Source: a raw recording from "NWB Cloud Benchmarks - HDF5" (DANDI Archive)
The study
The archive collection holds files for testing how file configuration affects performance in the cloud. The original experiment asks how hippocampal neurons represent position and context as virtual scenery is morphed between two extremes (0 and 1) from lap to lap.

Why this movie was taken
It is one excerpt of a routine session, not chosen for its content. Awake, head-fixed wild-type male mouse R6 runs a 450 cm virtual track for rewards. Two-photon imaging through an implanted cannula; region CA1 is inferred, not stated in the file. Neurons express jGCaMP7f (synapsin promoter), brighter as calcium rises. Left: fluorescence, fixed contrast. Right: dF/F against each pixel's 25th percentile in this clip, black -9.4% to white +114.7%, lightly smoothed, dim pixels damped. 185 frames, 0 to 59.5 s, about 0.32 s apart, each averaging 5 raw frames, so fast events are blurred. Rigid motion correction; no bleaching correction stated. Edges trimmed; scale unknown; view may be rotated or mirrored. Lap 45 (morph 0.25) ends 0.5 s; lap 46 (0.5) 2.8-19.4 s; lap 47 (0.75) 25.2-45.7 s; lap 48 (0.5) from 56.3 s. Reward 13.6 s; licking mainly about 12-18 s. Running is slowest around 21-24 s and 42-45 s.

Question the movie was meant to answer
Which cells change in fluorescence, when, and how does this relate to track position, scenery, running and reward?

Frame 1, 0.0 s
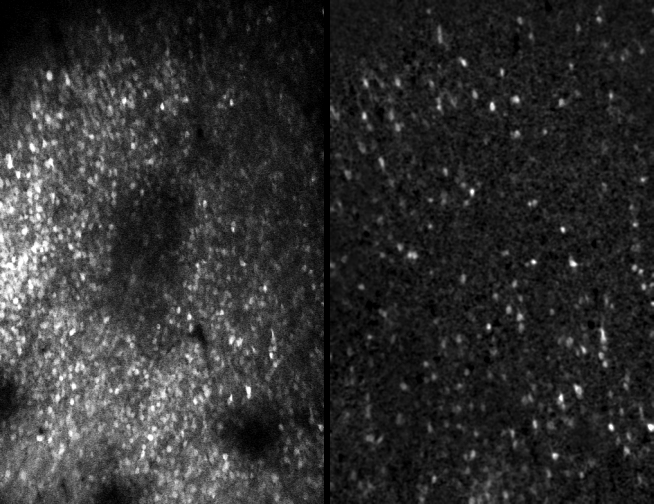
The sheet of packed cell bodies is probably the CA1 pyramidal layer, viewed through the cannula in an awake mouse. Its neurons make jGCaMP7f, and when one fires a burst, calcium enters through voltage-gated channels, the sensor binds it, and the soma brightens within a fraction of a second, then fades more slowly. The synapsin promoter does not exclude interneurons, so some active cells may be inhibitory. In other CA1 recordings, many pyramidal cells are place cells: entorhinal and CA3 inputs, held in check by local inhibition, let each fire in a limited stretch of track, and changing the scenery can change which cells fire. Morphing the scenery between laps tests whether this code shifts gradually or switches, and how reward and running bear on it.

Now the mouse is in the last half second of lap 45 (morph 0.25), and the population is sparsely active. Most labelled somata sit near baseline, while a scattered minority have raised calcium, with unlike neighbours side by side, as expected where place preference is not strongly mapped onto anatomy. One elongated signal may be a dendrite filling with calcium alongside its soma. Brighter resting tissue mostly reflects expression and focal depth, and the large dim patches are probably vessels or out-of-plane tissue. One frame cannot show position tuning.

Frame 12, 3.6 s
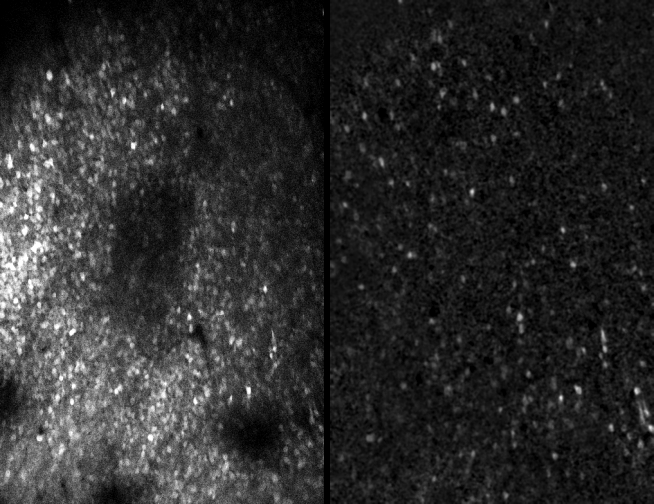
The population active at the end of lap 45 is winding down across the gap between laps and into the first second of lap 46 (morph 0.5). Many somata that began with high calcium fade gradually over the 3.6 s, probably because their firing has dropped while pumps and exchangers clear calcium. A few stay raised, which for a fast sensor suggests large earlier bursts or some continued spiking. The background also dips slightly, so focus or neuropil may contribute to the dimming.

A smaller set takes over: one soma brightens by 1.9 s and is fading by 2.9 s, and several near the upper edge of the layer rise at about 2 s and remain active. At the lower side margin, elongated processes brighten from about 1.3 s beside an already active spot, probably dendrites filling with calcium. Since these rises precede the lap start at 2.8 s, the new scenery cannot be their trigger, and no broad surge follows it yet.

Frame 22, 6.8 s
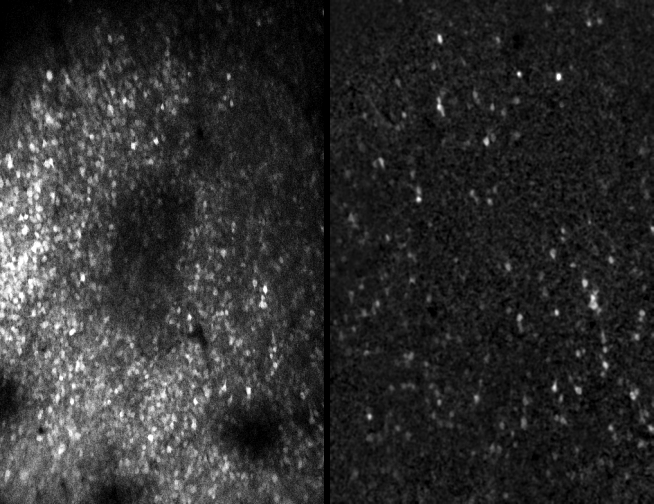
Different neurons are being recruited one after another as the mouse moves through the early part of lap 46, while most of the layer stays quiet. A soma in the lower part of the layer rises at about 4.2-4.5 s. Two near the top are clearly up by 5.2 s and stay bright. Another, beside the large dim patch, appears around 5.8 s, and one more in the upper layer strengthens by 6.8 s. Meanwhile an early active soma near that patch fades by about 4.5 s, and the dendrite-like processes at the lower margin are largely gone by 6.8 s.

This staggered turnover is what place cells with successive fields would produce, but one pass cannot separate position from elapsed time, speed or the morph 0.5 scenery. The lasting signals probably combine repeated spiking with slow calcium clearance.

A compact group near the other elongated process brightens from 5.2 s, probably neighbouring somata, although one cell with its proximal dendrites could contribute. Such local co-activity could be chance.

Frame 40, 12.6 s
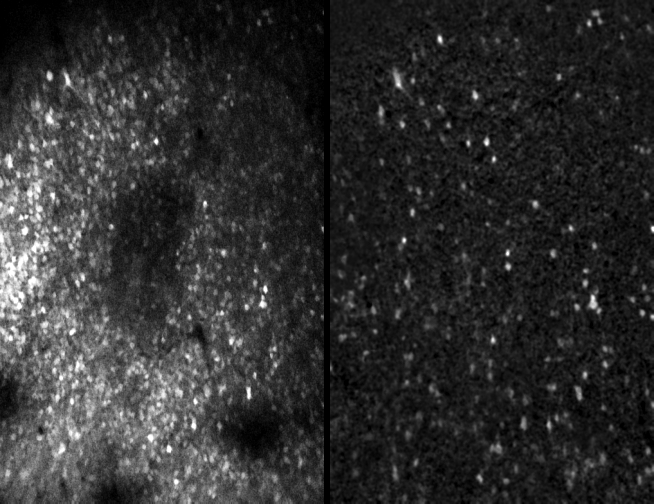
The active set keeps turning over as the mouse nears the reward. One of the two bright somata near the top loses more than half its signal by about 11 s and the other about half, while the one beside the large dim patch fades further. Meanwhile, a soma at the side margin switches on by 7.8 s. Another, past the dim patch, peaks around 9-11 s, and as it weakens a close neighbour appears by 12.6 s. This handover fits successive place fields, though a few somata stay bright throughout, so some activity is not brief.

The compact group peaks around 8-10 s and then partly fades, while the process below it dims earlier. Thin dendrites clear calcium faster than somata, so this does not settle whether they belong to one cell.

A cell in the upper layer climbs steadily from about 9 s, and by 12.6 s a thin process beside it, probably its dendrite, is also lit. This slow ramp begins more than 4 s before reward delivery at 13.6 s, so approach to the reward stretch, anticipation or early licking could drive it, but reward delivery itself could not.

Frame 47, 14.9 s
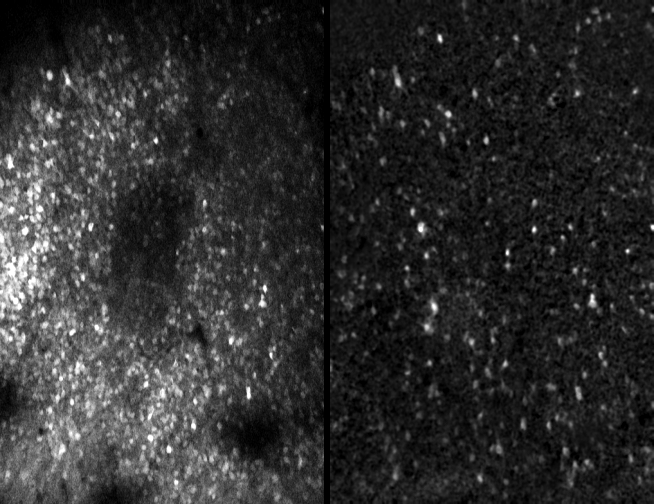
A burst of recruitment follows reward: about 33 of 658 measured sites rise between 14 and 15 s, against roughly ten per second over the preceding 10 s, and most reach half their rise between 14.5 and 15 s. They are scattered through the field, so this is a shared drive onto a sparse subset, not a layer-wide surge. Beside the large dim patch, one soma emerges from 13.9 s and is strongly active by 14.6-14.9 s. Another, across the patch, follows over the same period, and an upper-layer soma strengthens by 14.9 s. Reward, licking, slowing or location could drive them. Two neighbours below the patch begin faintly at about 12.3-12.6 s and build through 14.9 s. Both precede delivery at 13.6 s, so reward cannot have started them, though it may have sustained their rise.

Several pre-reward somata lose signal, and the upper-layer cell dims as its adjacent process becomes hard to see, probably because its bursting has eased. Others stay raised throughout, so the turnover is partial. In other CA1 imaging, a subpopulation moves its fields with the reward when that is relocated [PMC12229899], but one delivery cannot separate such cells from place cells here. Fine streaking in the upper layer at 13.6 s suggests motion, making small changes there unreliable, but the larger rises last for seconds.

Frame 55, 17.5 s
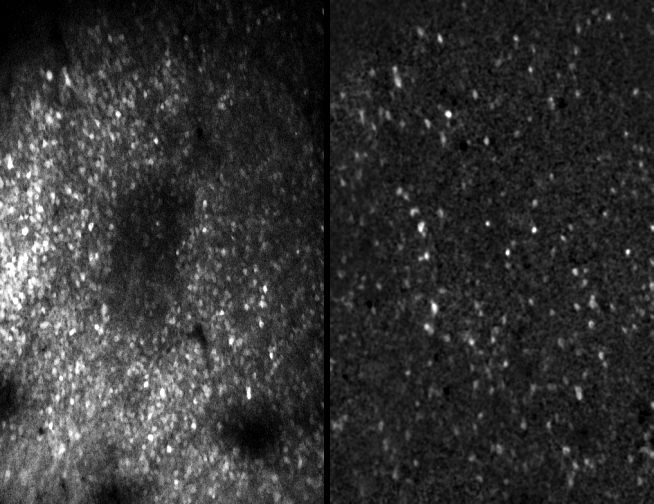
The post-reward population is being held and reshaped rather than replaced, as licking continues toward about 18 s. A soma within the large dim patch appears at 15.2 s, is strong by 15.8 s and eases by 17.5 s, so that patch contains labelled neurons and is not simply an empty vessel lumen. Beside it, several neighbours of the soma recruited after reward also rise by 15.8 s; that soma stays bright through 16.5 s, then weakens slightly. The upper-layer soma strengthens further and stays high, probably through repeated spiking. Position, consumption or slowing could sustain these signals. New recruitment falls to a few sites per second after the burst that followed reward, so most of the calcium seen now was set in motion before 15.5 s.

Other neurons drop out: a pair toward the side margin lights around 15.2-15.8 s and is weak by 17.1 s, and a cell across the patch fades.

Some soma-sized spots sit below their own baseline. Similar spots were present earlier in lap 46 and several have been dimming gradually since the start of the clip, so they do not mark a response to reward. They may be cells whose earlier activity has run down, although a focus shift could mimic this.

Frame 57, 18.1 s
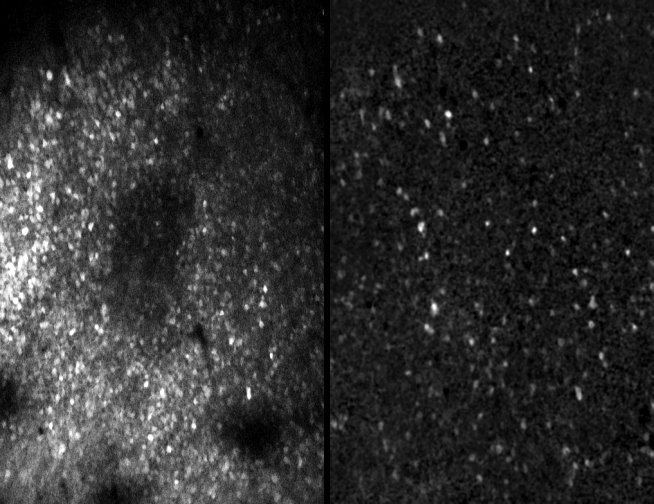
The post-reward population is mostly coasting, with little new recruitment as the main bout of licking ends. The soma within the large dim patch and another at its edge dim steadily over 0.6 s, probably because bursting has eased and calcium is being cleared. The neighbour across the patch, the upper-layer soma and the cells along the opposite side of the patch stay raised, so the signals do not shut off together. This argues against a single lick-locked drive, although the sensor's slow decay would hide a brief pause in spiking. One soma toward the side margin strengthens modestly.

The background also falls slightly by 18.1 s, so some of the faint, widespread dimming may be reduced neuropil activity or a focus change rather than individual cells going quiet. The soma-sized spots below baseline persist in the upper layer, making momentary noise unlikely, but whether they reflect reduced firing remains unresolved.

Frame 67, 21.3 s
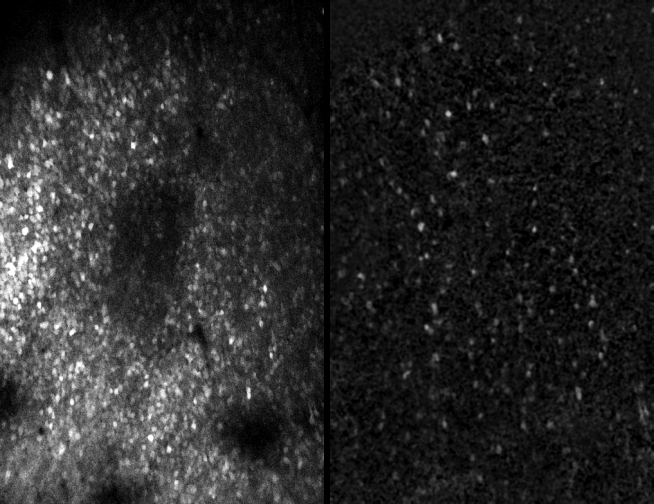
The post-reward population is running down as lap 46 ends at 19.4 s and the mouse slows. The bright upper-layer soma and those around the large dim patch fade gradually, most losing much of their signal by 20.4-21.3 s but not vanishing. This gradual fall probably reflects less bursting plus calcium clearance, rather than an abrupt shutdown at the lap boundary.

A few cells counter the trend: an upper-layer soma is clearly up by 20.4 s and another above the dim patch by 21.3 s. Thin processes toward the side margin also light around 20.4 s, probably dendrites filling with calcium; one weakens by 21.3 s, while a lower group persists. Processes in a similar place lit between laps 45 and 46, hinting at a link to the gap, but two occasions cannot establish it.

By 21.3 s the background has darkened. Reduced neuropil activity with slowing could contribute, but streaking in the upper layer suggests motion or a focus shift.

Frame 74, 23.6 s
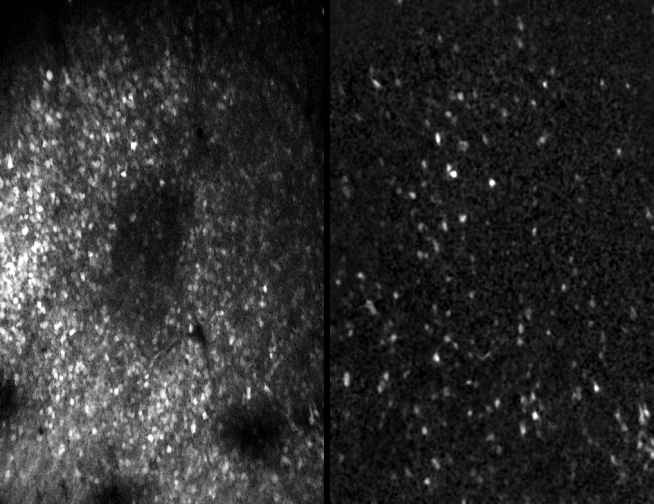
A new set of neurons becomes active while the mouse moves slowest between laps, reversing the earlier run-down. The soma above the large dim patch strengthens first, by 21.7-22.0 s. By 22.6 s, a soma at the patch's upper edge, an elongated upper-layer signal and a cluster beside the lower dim patch are also up. Most stay bright through 23.6 s, while another soma at the edge of the large patch joins around 23.3 s.

Some 46 of 658 sites gain more than 30% in 2.3 s while virtually none fall, so this recruitment is clustered in time, more like the burst after reward than the staggered turnover in early lap 46. The two share almost no cells, so neither is a general slowing signal. In other CA1 work, sharp-wave ripples during pauses drive cells together, but these cells climb over one to two seconds and a ripple lasts about a tenth of one. This frame rate and the lack of electrical recordings cannot identify ripples; slow-speed or gap-position coding is also possible.

The processes at the lower side margin strengthen and neighbours join, probably dendrites, supporting their link to the gap. However, a thin process appears beside a small dark gap whose outline also changes, so a focus shift may have brought some structures into view.

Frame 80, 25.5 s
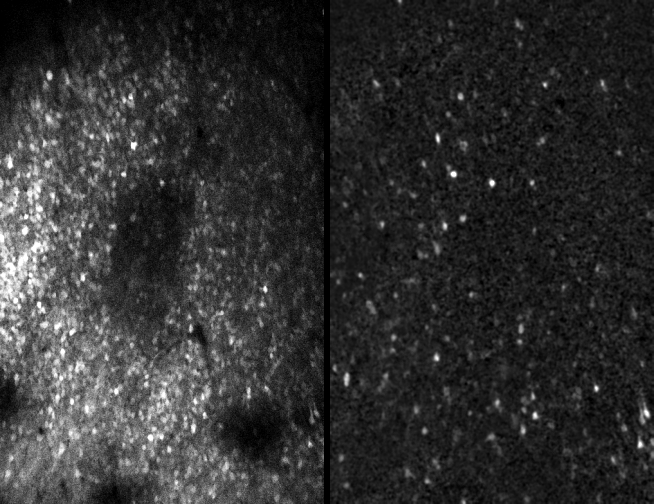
The cells recruited during the pause are thinning out as the mouse leaves its slowest stretch, but the change is partial and starts before lap 47. The two bright somata at the upper edge of the large dim patch hold their signal throughout. A brief burst would have begun to fade, so they probably keep spiking, which a single sharp-wave ripple would not explain. A close neighbour of one falls off by about 24.6 s, and several weaker cells around the patch also dim.

A few cells join: one beside the patch by 24.3 s, another across from it by 24.6-24.9 s. Both precede the lap start at 25.2 s, so the morph 0.75 scenery cannot have triggered them; resumed movement or gap position could.

The thin process beside the small dark gap fades from 24.3 s and is nearly lost by 25.5 s as the background lifts. This fits tissue returning toward its earlier focus, so some pause-related signals may be partly motion, though calcium clearance and recovering neuropil activity remain possible. The dendrite-like processes at the side margin persist in part.

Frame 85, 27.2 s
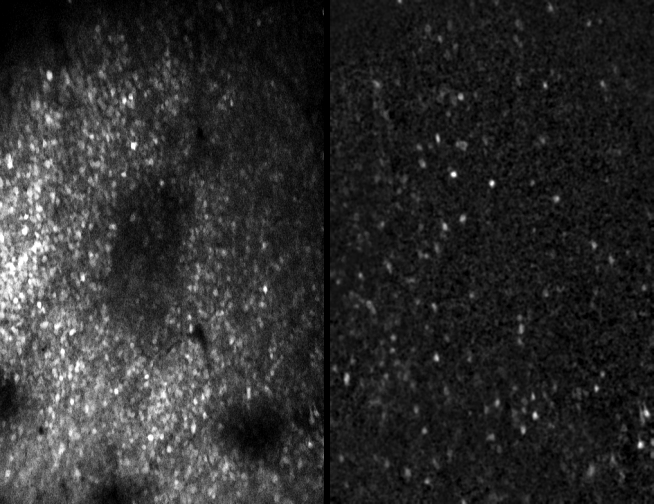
The neurons active during the pause are being carried into lap 47 while a few new ones join, so the code changes by overlap rather than by a reset at the lap boundary. The two bright somata at the upper edge of the large dim patch remain high through 27.2 s, only slightly weaker. They are therefore not simply slow-speed cells that switch off once movement resumes, though slow calcium clearance may prolong their signals.

Across the patch, three somata emerge faintly around 26.5 s and are clear by 26.8-27.2 s, while an earlier neighbour there fades. They begin after the lap start at 25.2 s, so position, resumed running or the morph 0.75 scenery could drive them. With only one pass, these cannot be separated.

The dendrite-like processes at the lower side margin dim gradually, as do several weaker cells. This keeps their link to the gap plausible, but calcium clearance or refocusing could look the same.

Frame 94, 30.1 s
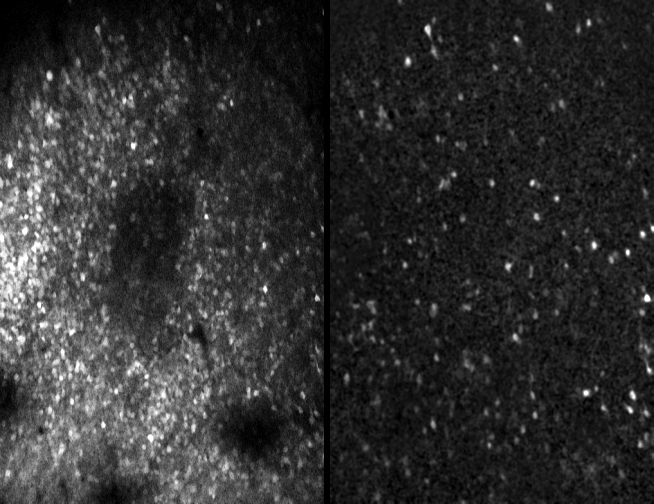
New neurons are recruited in sequence as the mouse runs into early lap 47, while cells carried over from the pause wind down. The two somata at the upper edge of the large dim patch weaken gradually through 30.1 s, probably as spiking falls and calcium clears. Meanwhile a cell near the top of the layer rises from about 28.1 s, with a short process beside it. A soma just above the lower dim patch builds from 27.8 s, and others across the large patch and along the side margin follow at about 29.1-30.1 s.

This staggering resembles early lap 46 and fits successive place fields, but morph 0.75 scenery and running remain confounded with position.

By 29.8 s, processes along the side margin, above the earlier group, also light up, so process signals in this region are not confined to the gap. The small dark gap changes outline again, however, so a focus shift may account for some of these late, simultaneous appearances.

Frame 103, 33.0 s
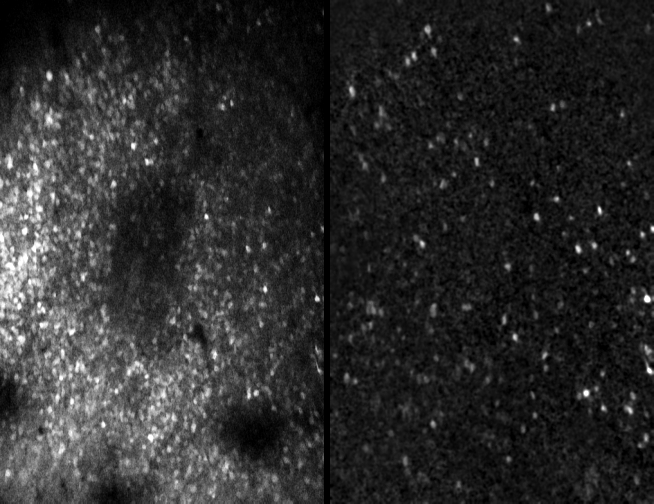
The mouse is still running through early lap 47 (morph 0.75), and active neurons keep handing over to others one at a time rather than in a burst. Across the large dim patch, a soma beside an already active neighbour is faint at 31.0 s and strong by 31.7 s. Another nearby is visible at 31.7 s and brightest at 33.0 s, while one on the patch's opposite edge starts faintly around 32.0 s. Two more in the upper layer are clear by 33.0 s. Meanwhile, a cell near the top of the layer and another beside the large patch's upper edge fade gradually, as expected when bursting eases and calcium is cleared.

The soma above the lower dim patch and one at the side margin stay bright, probably through continued spiking, so firing durations differ widely. Nearby, a thin process joined to a bright spot persists through 33.0 s. That makes a momentary focus shift less likely and weakens the idea that process signals there belong to the gap. No reward or main licking bout accompanies this turnover; position, scenery and time remain confounded.

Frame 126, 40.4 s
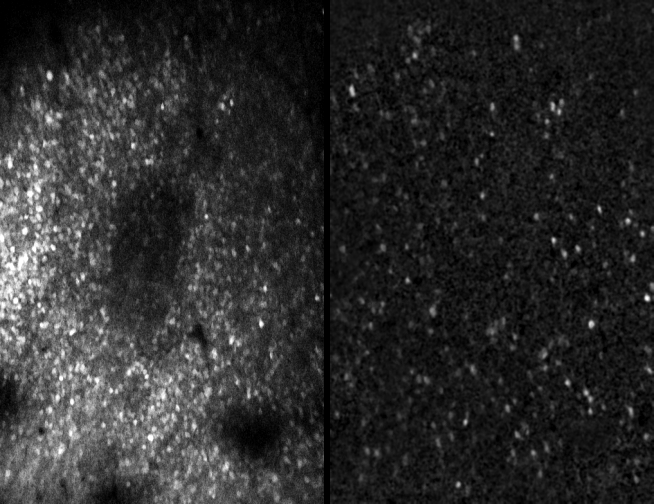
Active neurons keep handing over to others through lap 47 (morph 0.75), with firing of very different durations. The bright soma above the lower dim patch fades slowly, keeping about four-fifths of its signal at 36.9 s and about half at 40.4 s, so its bursting probably tapers rather than stops. As it fades, a short row of nearby somata strengthens by 36.9 s, then weakens by 40.4 s. Across the large dim patch, one soma is faint at 35.6 s but strong from 36.9 s through 40.4 s. Such a plateau probably needs continued spiking, as one brief burst should decay sooner.

Two upper-layer somata are up by about 36.9 s and later dim, while a neighbour of the second joins by 40.4 s. The thin process at the side margin also fades, although another soma there stays bright throughout.

At about 36-37 s the mouse passes the stretch near 340-350 cm where lap 46 was rewarded. No reward comes and licks are sparse; about a dozen sites rise within a second, roughly a third of the number after reward, and few are the same cells. Reward, scenery or speed could each explain the difference. Elsewhere the turnover fits successive place fields without needing reward.

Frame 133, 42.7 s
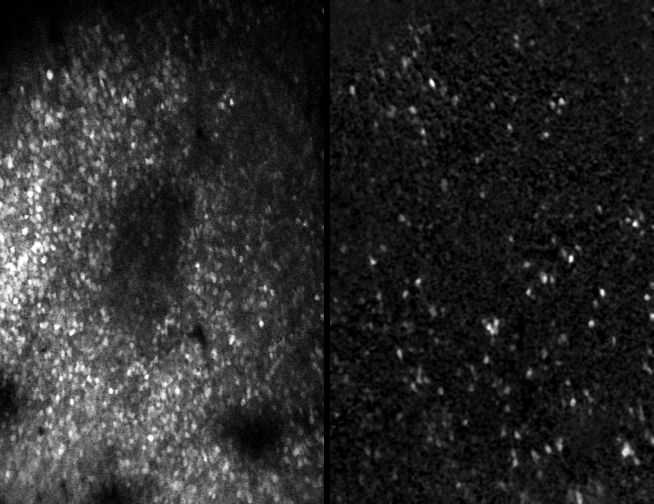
A larger set of neurons becomes active as the mouse slows almost to a stop late in lap 47 (morph 0.75). The first cells precede the slowing at about 42 s, but nearly half of those recruited reach half their rise together at 42.0-42.5 s. An upper-layer soma rises from 40.7 s and is strong by 42.0 s, and a compact group at the lower edge of the large dim patch builds from 41.1 to 42.7 s. Across that patch, several somata follow at 42.0-42.4 s, while a cluster beside the lower dim patch is clear by 42.4 s and brightest at 42.7 s. The earlier row of somata fades, as does a side-margin soma, probably through reduced bursting and calcium clearance.

A cluster near the lower dim patch also lit during the previous pause, but it was made of different cells, and across the field almost no cell is strongly active in both. Slowing alone therefore does not select these neurons. The first pause fell in the gap and this one near 430 cm, so end-of-track position or scenery fits better. Streaking in the upper layer and a darker background suggest motion or a focus shift, which could exaggerate some of these late rises.

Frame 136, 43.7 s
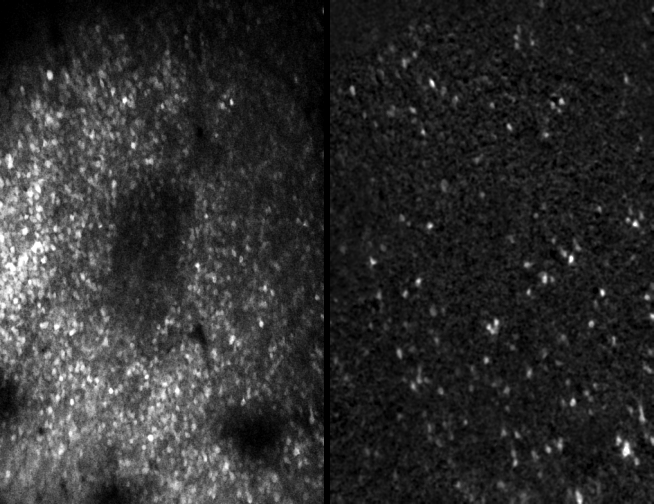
The population recruited late in lap 47 is mostly being held while the mouse stays slow, and only a few cells join. A soma beside the large dim patch is barely visible at 42.7 s, clear by 43.3 s and bright at 43.7 s, a steady rise that probably reflects repeated spiking. The upper-layer soma and several cells across the patch keep most of their signal. The compact group at the patch's lower edge dims modestly, as expected if its bursting has eased and calcium is being cleared.

Beside the lower dim patch, the bright cluster persists and a neighbour strengthens by 43.3-43.7 s. A thin process nearby also brightens progressively, probably a dendrite filling with calcium. Processes in this region also lit around the previous pause, but they first lit between laps 45 and 46, while the mouse ran at about 40 cm/s, so slowing is not required. Here lap 47 has not ended, so the gap is not required either; the end of the track is the common factor. The small dark gap's outline shifts again, so focus may contribute to the process signal.

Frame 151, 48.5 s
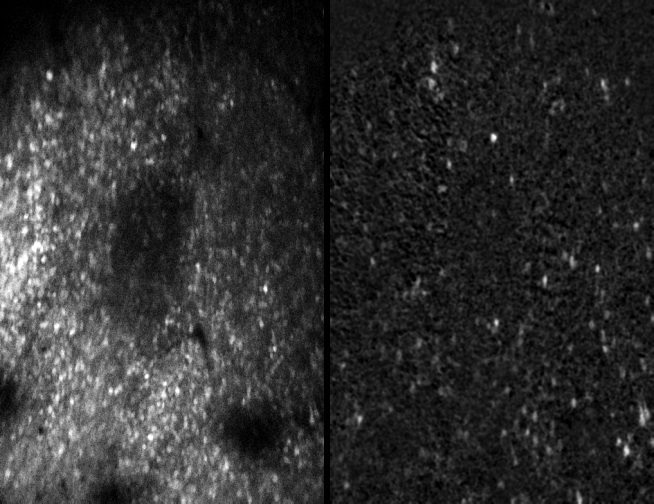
The late-lap population outlasts both the slow stretch and the end of lap 47, then runs down gradually. Activity is nearly unchanged across the lap boundary at 45.7 s, so leaving the track does not reset it. One soma across the large dim patch jumps by 44.0 s and stays bright through 46.9 s, and the cluster beside the lower dim patch holds similarly. Such persistence probably needs continued spiking, so slow running alone does not explain it. By 47.9-48.5 s most of these cells weaken, probably as bursting eases and calcium clears.

A new set joins during the gap, and part of it is familiar. An upper-layer soma is visible by 47.9 s and strong by 48.5 s, another near the top follows it, and a thin process, probably a dendrite, appears toward the side margin by 46.9 s. All three also rose in the gap after lap 45. Overall, 7 of the 21 sites recruited in that first gap rise again between 45.7 and 49.5 s, where chance predicts one or two, although the scenery just left differs. This suggests some cells code the return to the start, whichever lap preceded it. At 48.5 s, streaked cells and a longer small dark gap indicate motion, so part of the final, widespread dimming may be focus loss.

